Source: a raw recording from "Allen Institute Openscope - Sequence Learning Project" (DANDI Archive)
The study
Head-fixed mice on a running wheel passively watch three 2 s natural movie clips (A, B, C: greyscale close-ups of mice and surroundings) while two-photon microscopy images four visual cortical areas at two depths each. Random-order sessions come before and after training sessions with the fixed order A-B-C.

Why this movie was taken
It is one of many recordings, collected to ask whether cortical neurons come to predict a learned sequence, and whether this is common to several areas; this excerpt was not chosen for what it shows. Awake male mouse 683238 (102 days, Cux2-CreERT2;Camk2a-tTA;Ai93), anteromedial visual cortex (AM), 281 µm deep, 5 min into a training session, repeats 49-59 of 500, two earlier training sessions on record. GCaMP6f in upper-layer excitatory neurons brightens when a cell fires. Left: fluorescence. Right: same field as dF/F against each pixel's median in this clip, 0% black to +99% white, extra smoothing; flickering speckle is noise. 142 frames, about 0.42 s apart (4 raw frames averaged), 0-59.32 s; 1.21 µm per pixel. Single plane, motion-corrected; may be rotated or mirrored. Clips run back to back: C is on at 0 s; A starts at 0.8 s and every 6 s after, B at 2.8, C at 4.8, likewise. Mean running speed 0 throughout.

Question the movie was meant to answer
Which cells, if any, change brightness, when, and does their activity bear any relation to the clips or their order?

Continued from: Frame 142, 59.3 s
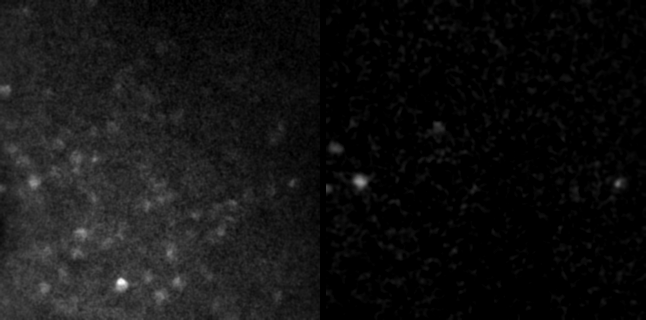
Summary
AM's upper-layer excitatory neurons combine visual, recurrent and state-dependent input. When one spikes, calcium entry brightens GCaMP6f, which then fades over about a second. Throughout the movie, a few cells were usually active at a time and the active set kept turning over, although the mouse sat still. Quiet stretches, such as 0.0 s and mid-C near 36 s, alternated with wider recruitment. About a dozen structures brightened together at 19.4 s, early in A, then diverged; by 21.0 s most had faded while another neuron surged across the A-to-B switch. Other group rises came during A from 25.2, 31.1, 37.4, 43.3 and 49.2 s, usually breaking into staggered courses, but also in C at 41.7 s. Beneath this turnover, one central neuron fired in eight successive Bs, from 9.3 to 51.7 s. The brightest resting soma stayed at its own baseline until about 39 s, when it filled many dendrites with calcium, then declined over seconds. A at 56.0 s was weak, and only a few cells were active at 59.3 s.

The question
The movie answers this largely for single cells and partly for the population. Scattered neurons change brightness, mostly for one to a few seconds. One central neuron is clearly tied to B: all eight of its bursts began 0.4 to 1.0 s after B's onset (9.3, 15.6, 21.5, 27.3, 33.2, 39.5, 45.4, 51.7 s), with dF/F from about 35 to 97%. It was silent in the first and last B. Weaker candidates include a cell near a corner that fired 0.3 to 0.6 s into four As and in no other clip (19.4, 31.1, 37.4, 43.3 s). Across the field, new transients began most often in A and least in C, about 2.1 per frame against 0.9, but participants and latencies varied and A was weak at 56.0 s. Most other firing shows no reliable relation to the clips. Because the order never changes here, a response to a clip's images cannot be separated from a response to its place in the sequence. With no shuffled order, omission or blank period, prediction cannot be tested.

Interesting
1. One neuron kept its moment in B while its strength varied almost threefold and it twice stayed silent. In mouse V1, neurons also fire brief episodes at fixed moments of a repeated movie with variable gain (PMC8397750). I am confident of the timing, less so of its cause. Following this cell through all 500 repeats and through random-order sessions would show whether B needs A before it.

2. One neuron lit dendrites over 100 µm long at about 39.1 s, and the branches fell from about 26% to 10% above baseline in one 0.4 s step, before the soma. This probably reflects a strong burst with back-propagating or dendritic spikes and faster clearance in thin processes. I am confident of the event, but less so of the mechanism, since display clipping and focus affect the comparison. Faster imaging with electrophysiology, or blocking dendritic calcium channels, would test it.

3. Group rises in A broke into staggered cell courses, sometimes with a brief diffuse signal, and their size varied although running stayed at zero (strong at 31.6 and 43.3 s, weak at 13.0 and 56.0 s). Arousal, eye position or adaptation could gate a shared input. Confidence is moderate for the staggering and low for its cause; pupil and eye tracking across all repeats would test it.

